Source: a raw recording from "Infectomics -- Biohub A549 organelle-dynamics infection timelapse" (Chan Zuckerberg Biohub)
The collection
Live A549 human lung adenocarcinoma cells carrying fluorescent organelle reporters are imaged in 3D over time, with or without virus, on Mantis, a label-free and light-sheet fluorescence microscope. With this marker, six fields of uninfected cells (well C1) and six of cells given Zika virus at MOI 5 (well C2) were filmed.

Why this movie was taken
It is one uninfected control field, with no virus or vehicle added. Top panel: fluorescence; green = G3BP1, a cytosolic protein that gathers in stress granules; magenta = mCherry viral infection sensor. From general knowledge, not the record, such sensors are anchored in the endoplasmic reticulum and move into the nucleus once cut by the viral protease. Bottom panel: label-free phase of the same field, one plane. 66 frames, 10 min apart, from 3 to 13.83 h after the plate's other wells were infected (taking the archive's hours as the first frame); 0.187 µm per pixel. Fluorescence is a projection that may not span the whole cell depth, at gamma 0.7 and fixed contrast; the brightest parts can saturate. Bleaching, drift and focus are uncorrected. Fields of one well may overlap. Nobody chose this field for what it shows.

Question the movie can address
Without virus, how do G3BP1, the sensor and the cells look and behave over about 11 h?

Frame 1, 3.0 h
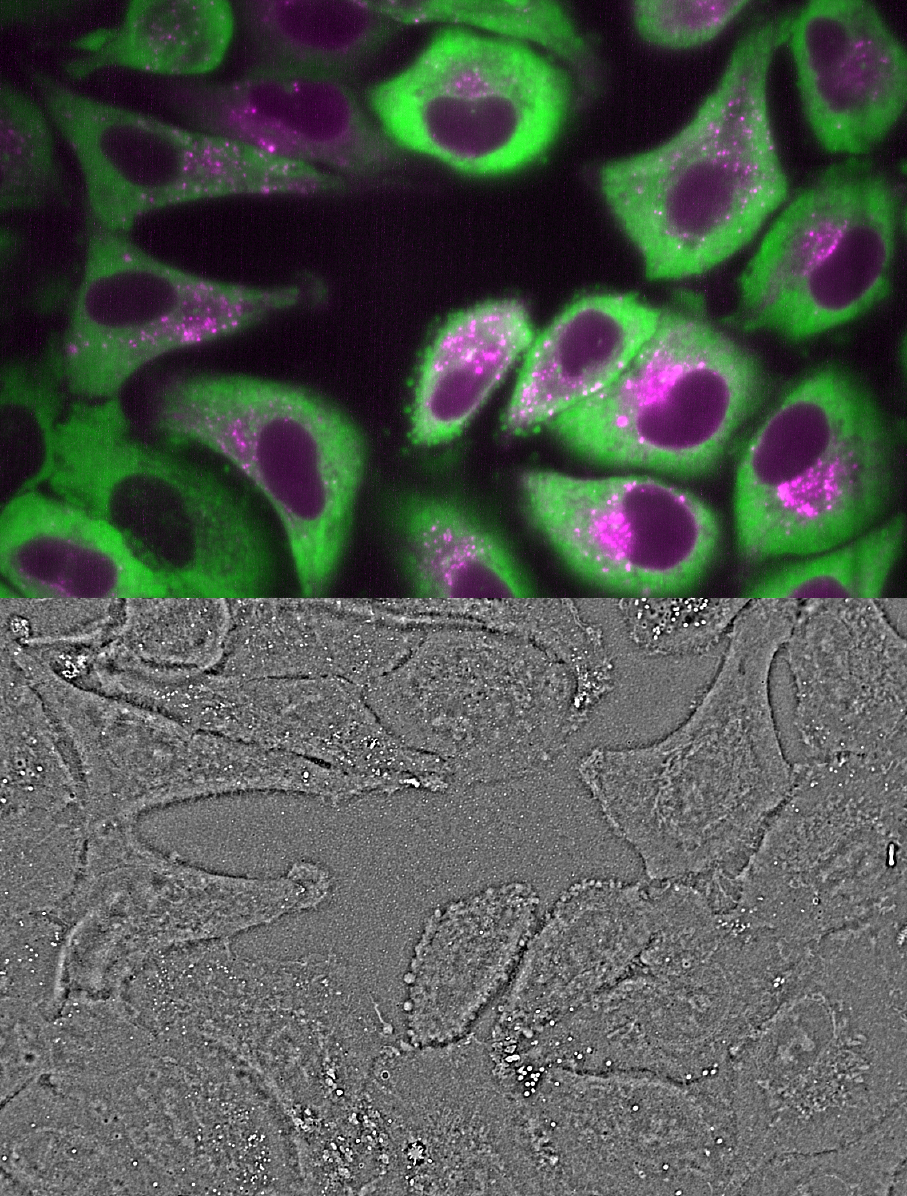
These A549 cells form a loose epithelial sheet around a cell-free gap and, with no virus present, they show the baseline against which Zika effects would be judged. G3BP1 is an RNA-binding protein. In other work, stalled translation during stress releases mRNAs that G3BP1 condenses into stress granules. The sensor should stay on the ER until a viral protease frees its mCherry to enter the nucleus, as a similar reporter does in dengue infection but not in mock-infected cells (PMC9640912).

The cells look unstressed by this measure: G3BP1 fills the cytoplasm smoothly, is largely excluded from nuclei and forms no obvious granules, although its level differs between cells. Most of the bright sensor gathers in puncta, often clustered beside the nucleus, which are probably lysosomes or Golgi-region compartments holding acid-resistant mCherry. A thin rim also lines about half the nuclei, probably a fainter pool in the nuclear envelope and adjoining ER, though no ER network resolves. Nuclei carry a weak, even sensor signal, so some nuclear mCherry signal exists without viral protease, perhaps from leaky cleavage or out-of-focus light.

Most cells are flat and spread, and several reach tapered processes along or into the gap. Two smaller, neighbouring cells have beaded margins, with G3BP1-containing cytoplasm filling the beads. These are probably surface blebs; the pair could be daughters respreading after division, or cells that are retracting or stressed. Their later behaviour should help separate these options.

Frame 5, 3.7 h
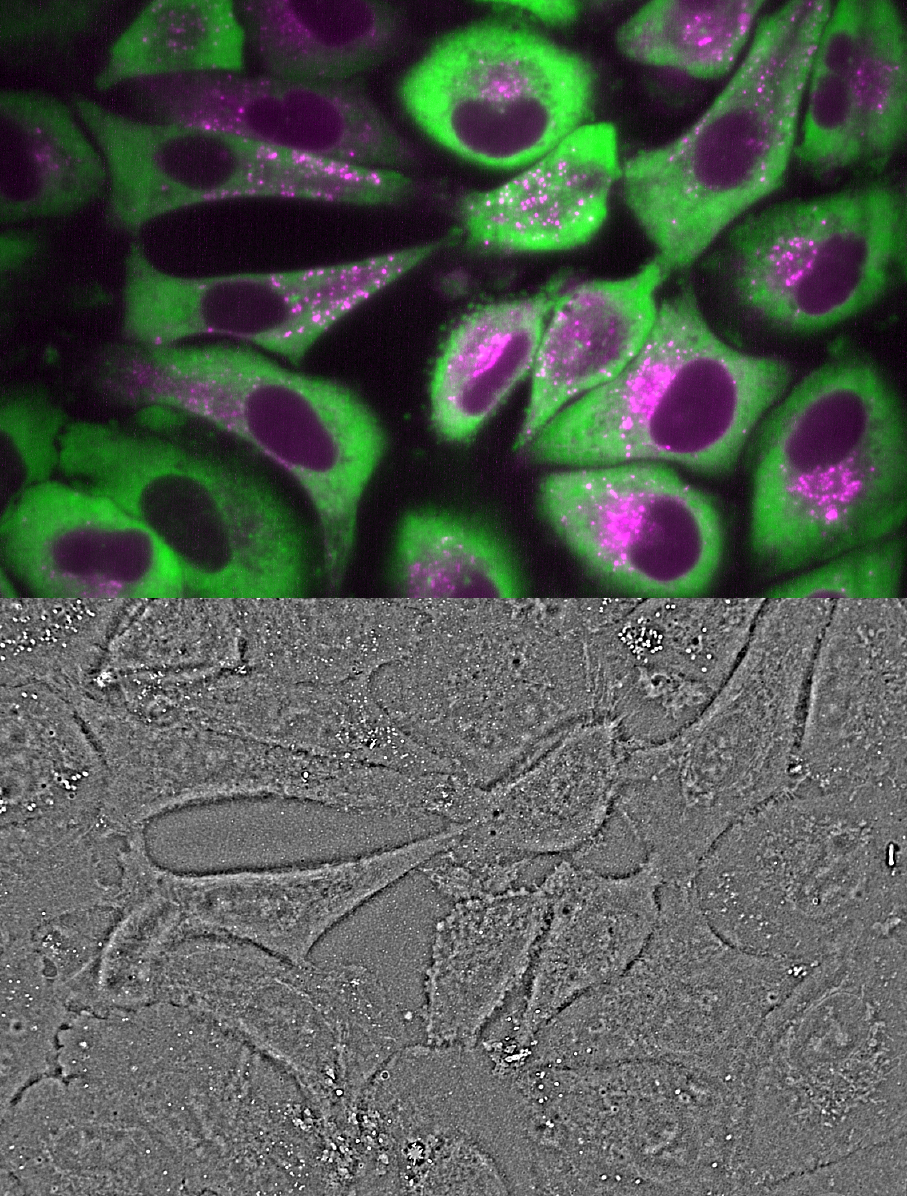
The cells are closing the gap by active migration. One G3BP1-bright cell squeezes between two neighbours at its upper edge, pushes a broad, thin lamella into the open space by 3.5 h, then brings its body in behind it by 3.7 h. This advance of roughly 20 µm in about 20 min is probably driven by actin at the front and myosin contraction at the rear. The lamella looks faint because it holds little cytoplasm. The cell's sensor puncta travel with it, spread through the body. At 3.5 h they lie beside a G3BP1-poor oval about 8 by 6 µm, probably a small nucleus.

From the opposite side, a neighbour's process loses its rounded tip and draws out into a straight taper that meets the newcomer, narrowing the gap into smaller spaces.

The beaded pair stays attached and motile. One still carries beads, while the other pushes a lobe over its neighbour at 3.2 h, withdraws it by 3.3 h, and later extends toward the cell above. That argues against imminent death but does not settle whether they are daughters. G3BP1 stays without obvious granules, and no nucleus clearly gains sensor, so this remodelling occurs without visible stress-granule assembly.

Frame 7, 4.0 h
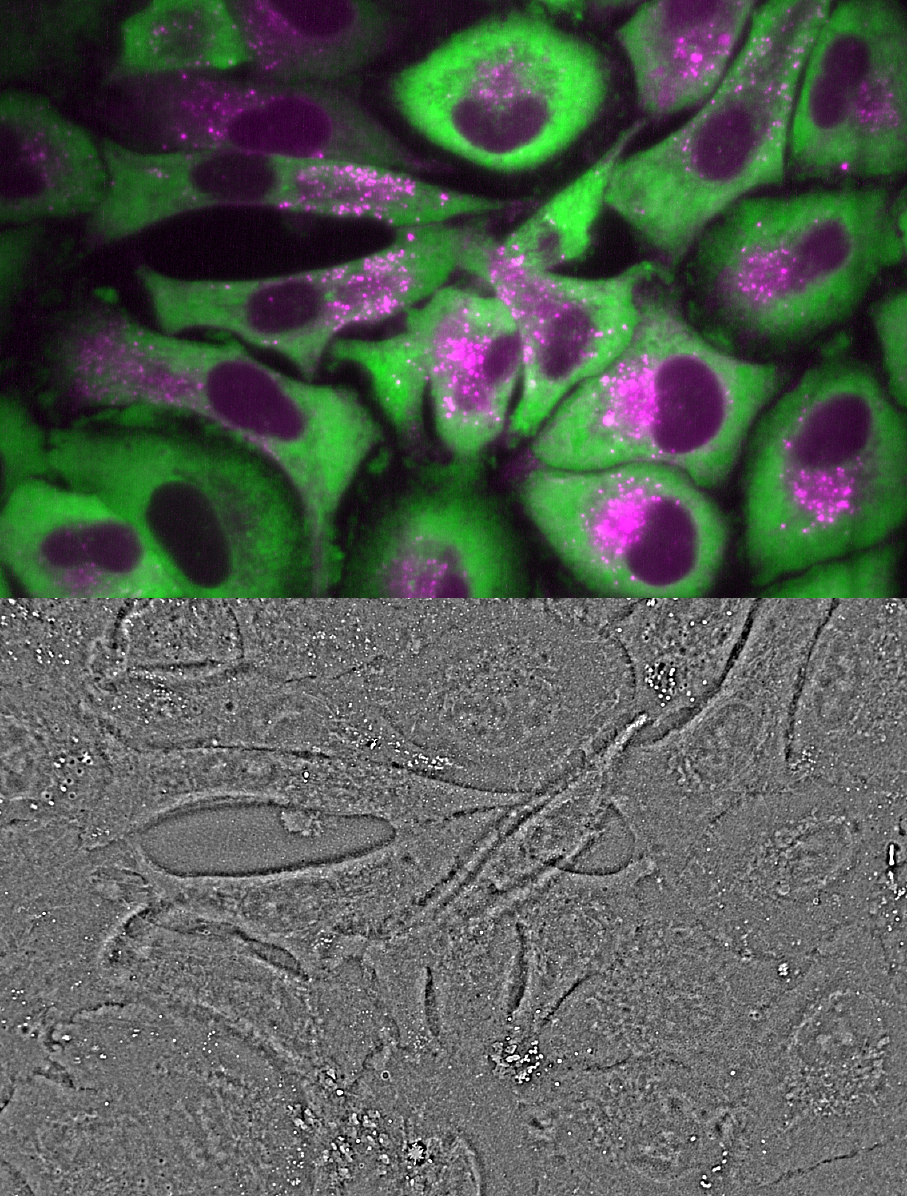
The cells have now filled most of the central gap by crawling and spreading. The G3BP1-bright migrant elongates by 3.8 h and sends a blunt front over the top of the formerly beaded pair, leaving its rear as a narrowing tail by 4.0 h. Its puncta mostly lie ahead of a small oval excluding G3BP1, probably a squeezed nucleus, though a vacuole is possible.

The beaded cell has a smooth margin by 3.8 h. Its blebs have probably been resorbed as its actin cortex recovered, favouring respreading over injury. By 4.0 h a bright lobe reaches into the gap beside it, but cell overlap hides whether it belongs to this cell or to the migrant. The two neighbours lining the elongated hole broaden their tapered tips into lamellae that close in on one end, shortening it by roughly 10 µm.

G3BP1 brightens smoothly in these lobes, as expected of thicker cytoplasm, without obvious granules, and no nucleus clearly gains sensor.

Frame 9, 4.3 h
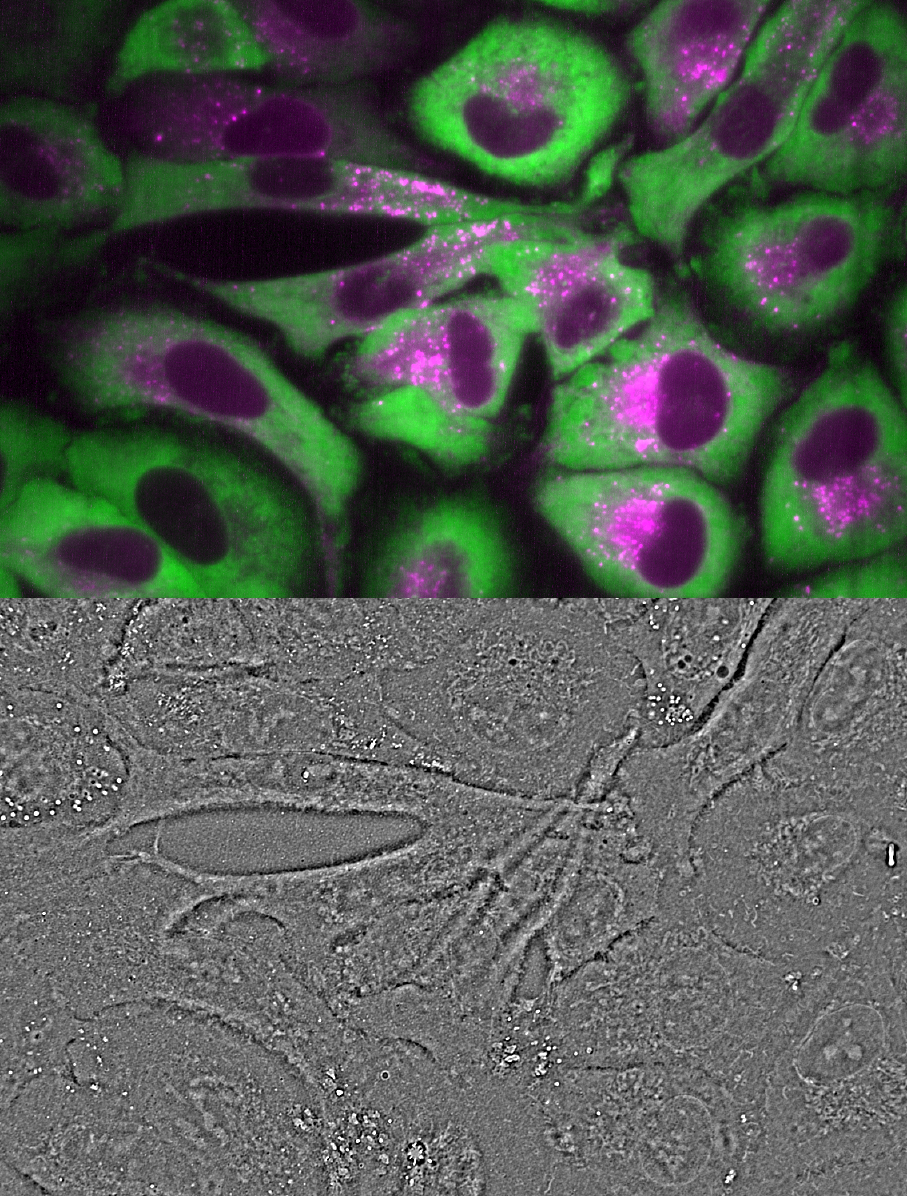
The cells have shifted from filling the gap to contracting across it. The migrant's bright tail shortens to a compact triangle by 4.2 h, then leaves only a small remnant at the upper junction by 4.3 h, probably through myosin-driven retraction after its adhesions weakened. Phase ridges fan out from this junction over the central cells. They could be folds or actin-rich fibres under tension.

The lower neighbour lining the hole moves its nucleus roughly 15 µm toward the junction, and its punctate compartments crowd ahead. The hole lengthens again by several micrometres, and a slit widens between the two central cells, so closure is not one-way. The bright lobe beside the formerly beaded cell swings beneath its body.

The oval I read as a squeezed nucleus is no longer visible by 4.2 h. The migrant's middle now lies among its neighbours, so the oval may simply have moved forward out of view, and its loss does not tell a nucleus from a vacuole. G3BP1 remains without clear granules, and no nucleus clearly gains sensor.

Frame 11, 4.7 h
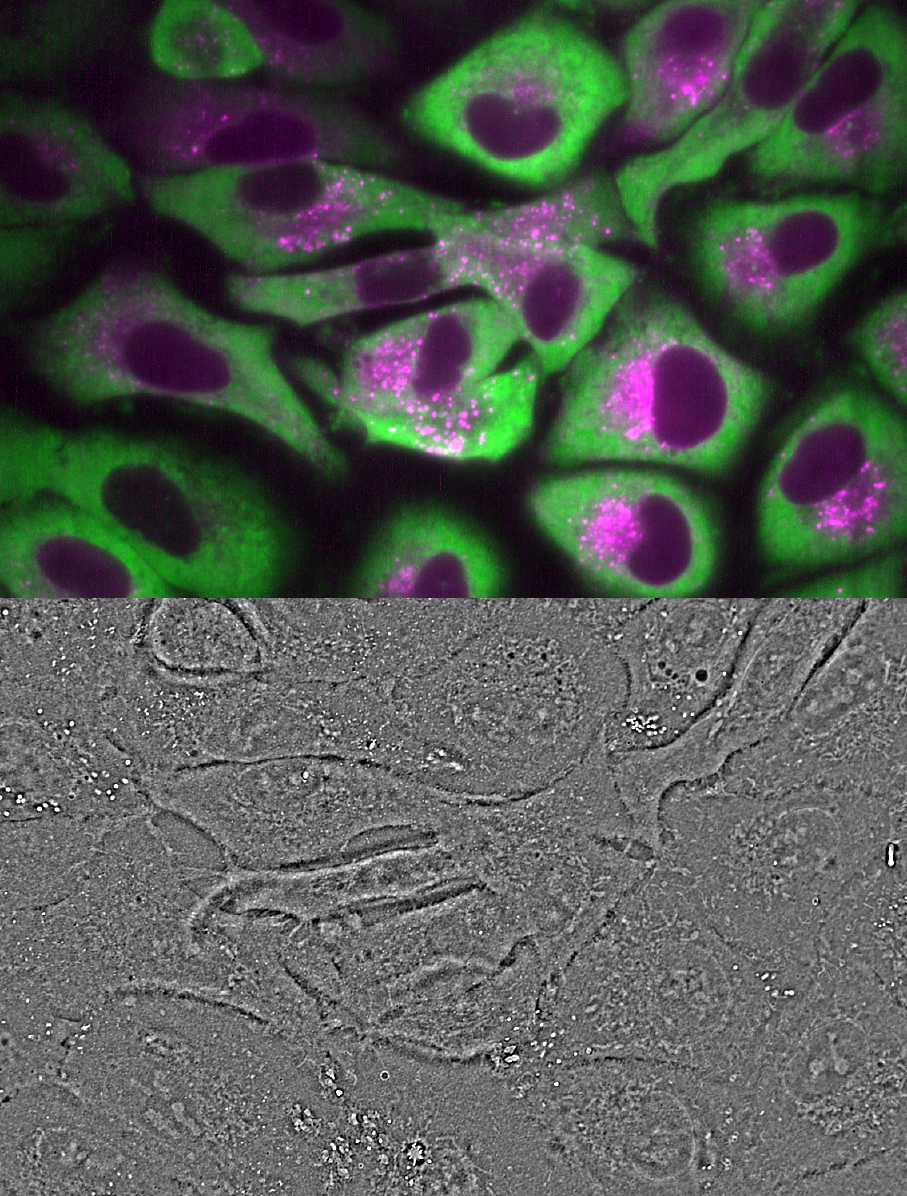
The migrant has let go of its trailing anchor, and the cells around it resettle. Its tail remnant at the upper junction thins to a spike by 4.5 h and is gone by 4.7 h, when the phase ridges fanning from it have also disappeared. The ridges were therefore probably the migrant's own stretched body or tension folds. The bright lobe beside the formerly beaded cell gains many sensor puncta and a sharp edge by 4.7 h, while that cell keeps its own perinuclear cluster. I now favour the lobe being the migrant's body, its organelles drawn in as the rear recoiled, though its nucleus is still hidden.

The upper neighbour spreads a broad lamella into the elongated hole, reducing it to a slit by 4.7 h. The lower neighbour narrows and draws in its tapered end, opening a slit along its other side. Near the field's upper edge, a G3BP1-bright cell compacts, perhaps retracting or rounding early for division.

G3BP1 still forms no clear granules, and no nucleus visibly gains sensor.

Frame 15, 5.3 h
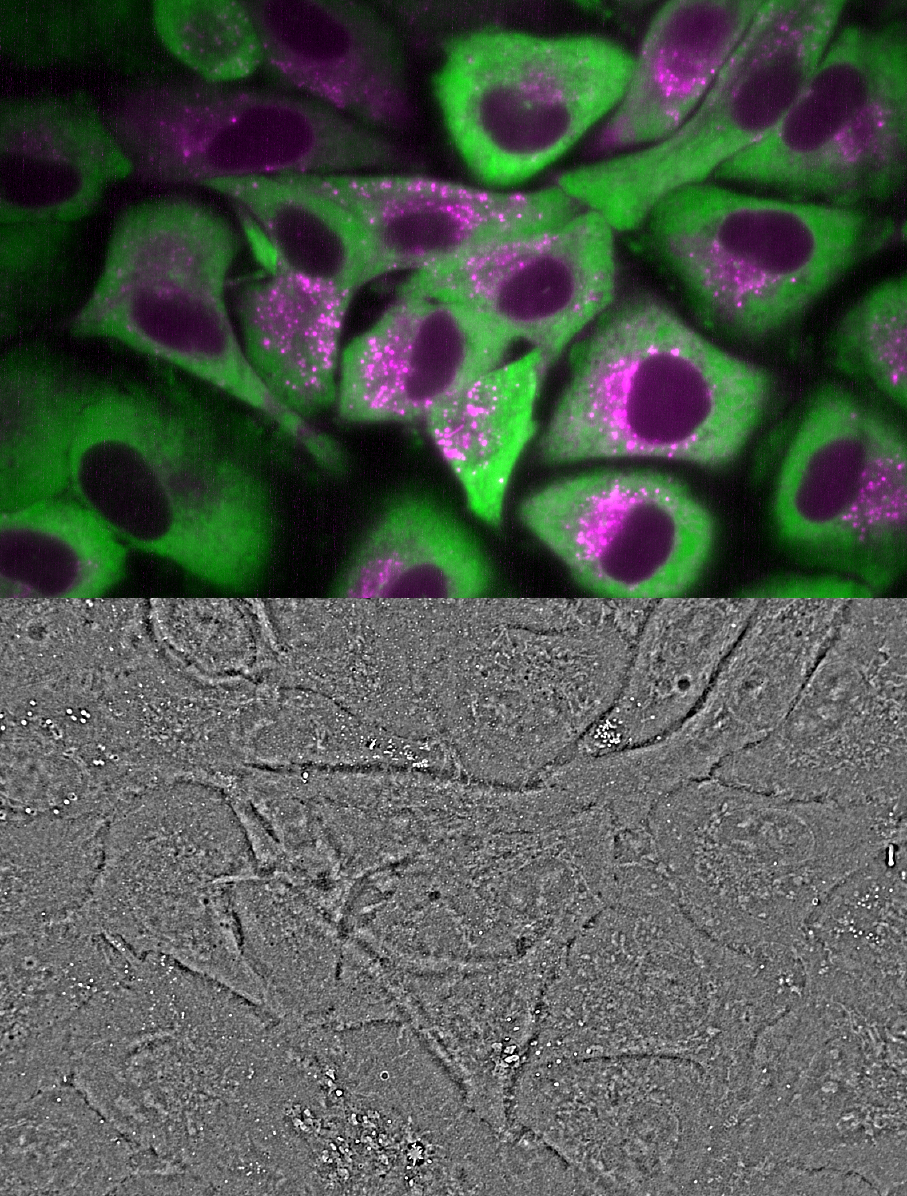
The neighbours around the former hole exchange places, so the sheet is behaving like a fluid, with cells crawling past or over each other. The lower neighbour shifts its nucleus up against the upper one by 4.8 h, and by 5.0 h its nucleus and puncta lie on the far side. It then spreads along the group's upper margin as a long, tapered cell. The upper neighbour turns the opposite way, sending its puncta-filled cytoplasm down into the vacated space. The original slit closes, but a new hole opens beside the formerly beaded cell, so tension is probably being redistributed.

The bright lobe slides out from beneath that cell and draws into a wedge. Although much more exposed, it shows no nucleus. This weakens my reading of it as the migrant's whole body: its nucleus may still be hidden under the neighbour, or the lobe may be an attached extension or an enucleate fragment.

G3BP1 stays without clear granules, and no nucleus visibly gains sensor despite this rapid rearrangement.

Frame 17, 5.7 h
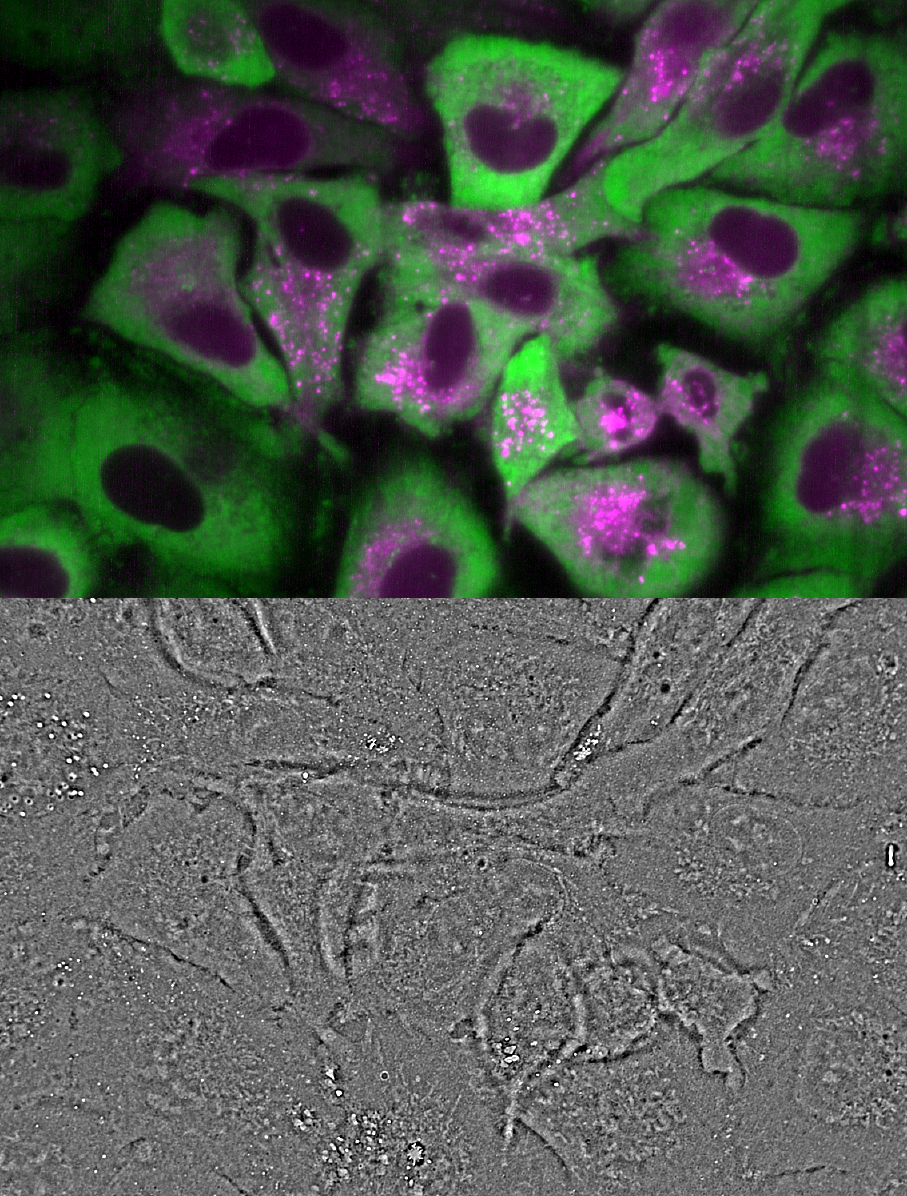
A cell beside the wedge divides, giving a clear view of mitosis in uninfected cells. At 5.3 h it is spread around a large, sharply bounded nucleus. By 5.5 h it is rounded, with fine retraction fibres, and G3BP1 enters the former nuclear area, as expected once the envelope breaks down. By 5.7 h two daughters touch at a narrow neck, each with a small G3BP1-poor nucleus probably reforming. Mitosis in 20 min would be unusually quick, so I would check the frame interval.

The daughters' lobed margins strengthen my view that the first beaded pair was post-mitotic. One daughter holds a brighter puncta cluster, so these compartments may be shared unequally. The cell below is probably entering mitosis: its nuclear boundary dissolves and G3BP1 reaches inside.

Above, the G3BP1-bright cell with a notched nucleus spreads a broad lobe onto the group. The smaller cell that compacted at the upper edge stays a smooth-edged oval without rounding fully or dividing, so my suggestion of early mitotic rounding gains no support. The wedge still shows no nucleus. G3BP1 forms no clear granules, even in dividing cells.

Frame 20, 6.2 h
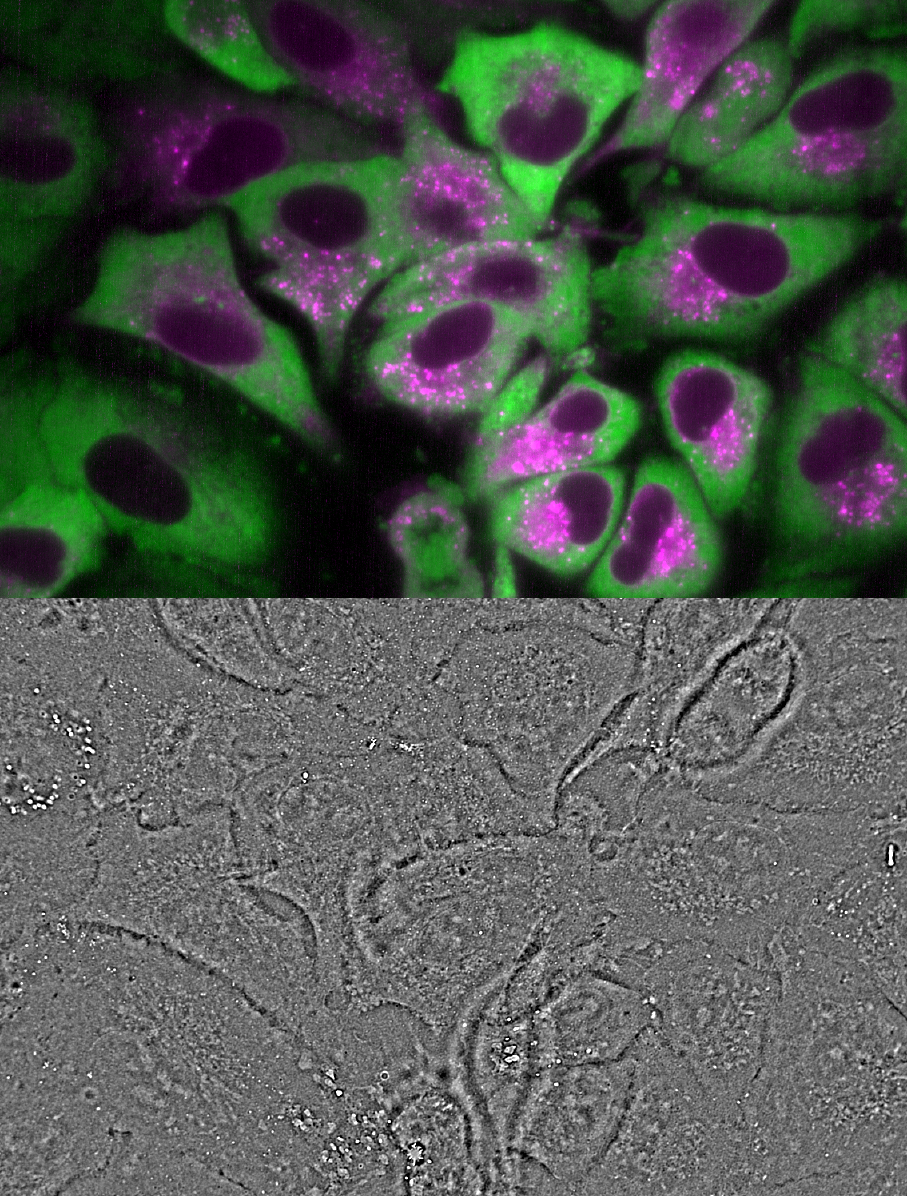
Several uninfected cells are cycling through mitosis, so division is normal in this sheet. The cell I thought was entering mitosis rounds up by 5.8 h, its sensor puncta pushed into a ring around a G3BP1-filled centre, as expected if spindle and chromosomes exclude these compartments. By 6.0 h it has two daughters with lobed nuclei, which enlarge and become smoother-edged by 6.2 h. The earlier daughters follow the same course and both carry large puncta clusters, weakening my suggestion of unequal sharing. A second apparent 20-min mitosis keeps the frame interval in doubt.

Two more cells are probably dividing at 6.2 h: a broad cell at the field's lower edge contracts, with G3BP1 filling its nuclear area, and an upper cell withdraws its long process, becomes oval and loses its nuclear outline. The upper-margin cell's nucleus also blurs, from prophase or overlap.

The wedge stretches and slips beneath a daughter, still showing no nucleus. G3BP1 forms no clear granules, and reformed nuclei gain no unusual sensor signal.

